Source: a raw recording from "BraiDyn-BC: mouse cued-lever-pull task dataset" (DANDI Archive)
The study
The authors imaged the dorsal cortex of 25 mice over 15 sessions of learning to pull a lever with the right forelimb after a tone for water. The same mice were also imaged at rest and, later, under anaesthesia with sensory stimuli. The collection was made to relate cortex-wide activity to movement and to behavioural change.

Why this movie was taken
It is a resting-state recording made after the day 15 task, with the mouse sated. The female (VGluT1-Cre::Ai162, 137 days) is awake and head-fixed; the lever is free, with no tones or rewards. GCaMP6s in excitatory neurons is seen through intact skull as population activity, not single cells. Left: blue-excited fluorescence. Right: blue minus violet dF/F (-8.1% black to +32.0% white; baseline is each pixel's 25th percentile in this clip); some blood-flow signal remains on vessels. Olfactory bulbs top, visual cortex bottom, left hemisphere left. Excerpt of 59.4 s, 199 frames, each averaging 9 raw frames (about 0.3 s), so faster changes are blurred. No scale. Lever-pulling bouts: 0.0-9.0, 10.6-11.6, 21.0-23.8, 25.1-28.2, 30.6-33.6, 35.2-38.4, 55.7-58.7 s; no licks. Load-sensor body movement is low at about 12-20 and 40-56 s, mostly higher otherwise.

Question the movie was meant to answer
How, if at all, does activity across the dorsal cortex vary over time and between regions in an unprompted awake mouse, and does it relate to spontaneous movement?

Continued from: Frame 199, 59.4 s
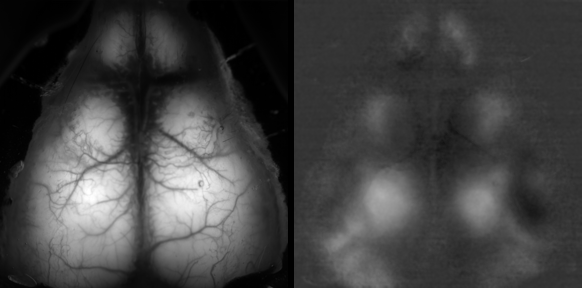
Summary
The dorsal cortex of this awake, unprompted mouse moves among a few bilateral activity patterns. GCaMP6s reports pooled calcium in excitatory neurons, whose thalamic, long-range cortical and callosal links probably coordinate these patterns.

During body movement, with or without pulling, a posterior state prevails: medial parietal patches (probably hindlimb and trunk somatosensory cortex), an arc running posterolaterally from them and, variably, visual cortex are active (0.0, 26.1, 33.3, 34.8, 56.4 s). Lateral bursts join it at 23.4 and 29.7 s. Deep frontal-lateral troughs follow around 9.9, 24.9 and 39.0 s, when body movement has dropped.

When the body is quiet (about 13-19 and 40-55 s), activity shifts to frontal motor and lateral, probably whisker, cortex, while parietal and often visual cortex fall. Irregular lateral volleys, about 1-2 s apart, are broken by widespread troughs (44.7, 48.6 s) and abrupt recoveries (45.6, 48.9 s). The olfactory bulbs are high in movement and low in stillness, but partly independent moment to moment, perhaps with sniffing. Renewed movement brings back the posterior state at 21.3 and 56.4 s.

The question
The movie answers the first part clearly: activity varies strongly within fractions of a second to several seconds, and differs between regions. Compare parietal activity at 0.0 s, the posterolateral burst at 29.7 s and the frontal remnant at 44.7 s.

For movement, the answer depends on region. Averaged over 2 s, medial parietal activity follows body movement closely (correlation 0.95 left, 0.89 right), better than it follows lever pulling (about 0.7). Its drop during pulling at 4.5 s and its persistence between pulls at 34.8 s both match the load sensor. The same parietal relation appears in this mouse during the task and in two other resting mice (0.83-0.88). Frontal cortex runs opposite to movement here (about -0.7), but this reflects the contrast with two quiet periods and vanishes within the moving periods; in the two other resting mice frontal cortex instead rose with movement. Lateral cortex shows almost no overall relation, and large fluctuations occur in stillness (44.7-48.9 s). Movement therefore accounts well for slow posterior activity, but not for frontal-lateral fluctuations. In other mice too, rest enlarges anterior lateral frontal fluctuations while locomotion activates hindpaw cortex (PMC10592480). Without face, pupil or sleep measures, cause cannot be assigned, and blood-flow correction is incomplete.

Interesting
1. Quiet-state silence and recovery. Lateral, parietal and visual cortex fall together at 44.7 s; medial frontal and retrosplenial cortex recover first at 45.3 s, but no area clearly leads at 48.9 s. This could be a synchronised down-to-up transition with variable starting points. The events are clear; the mechanism is a guess. Test with faster imaging, cortical and thalamic electrodes, pupil and EEG, then thalamic silencing.

2. Partly independent olfactory bulbs. They stay high as cortex dims at 4.5 s, fall to the display floor while frontal cortex is strongly active (18 s), and dip as lateral cortex peaks (23.4, 30.6 s), but rise with it at 28.5 s. Separate sniff-driven input is plausible. I am confident of the dissociation, less of its cause. Record breathing and block nasal airflow.

3. Split sensory cortex. The arc and parietal patches remain active while a lateral core is low (24.3, 36.6 s), and the 23.4 s burst is right-led. The core may be whisker cortex, but right-whisker stimulation under anaesthesia favoured left posterolateral cortex including the arc's outer end, so the arc could itself be whisker-responsive, perhaps the rostrolateral area. I am confident of the pattern, but not the labels. Map areas with single-whisker and limb stimulation, film whiskers and posture, and trim whiskers.

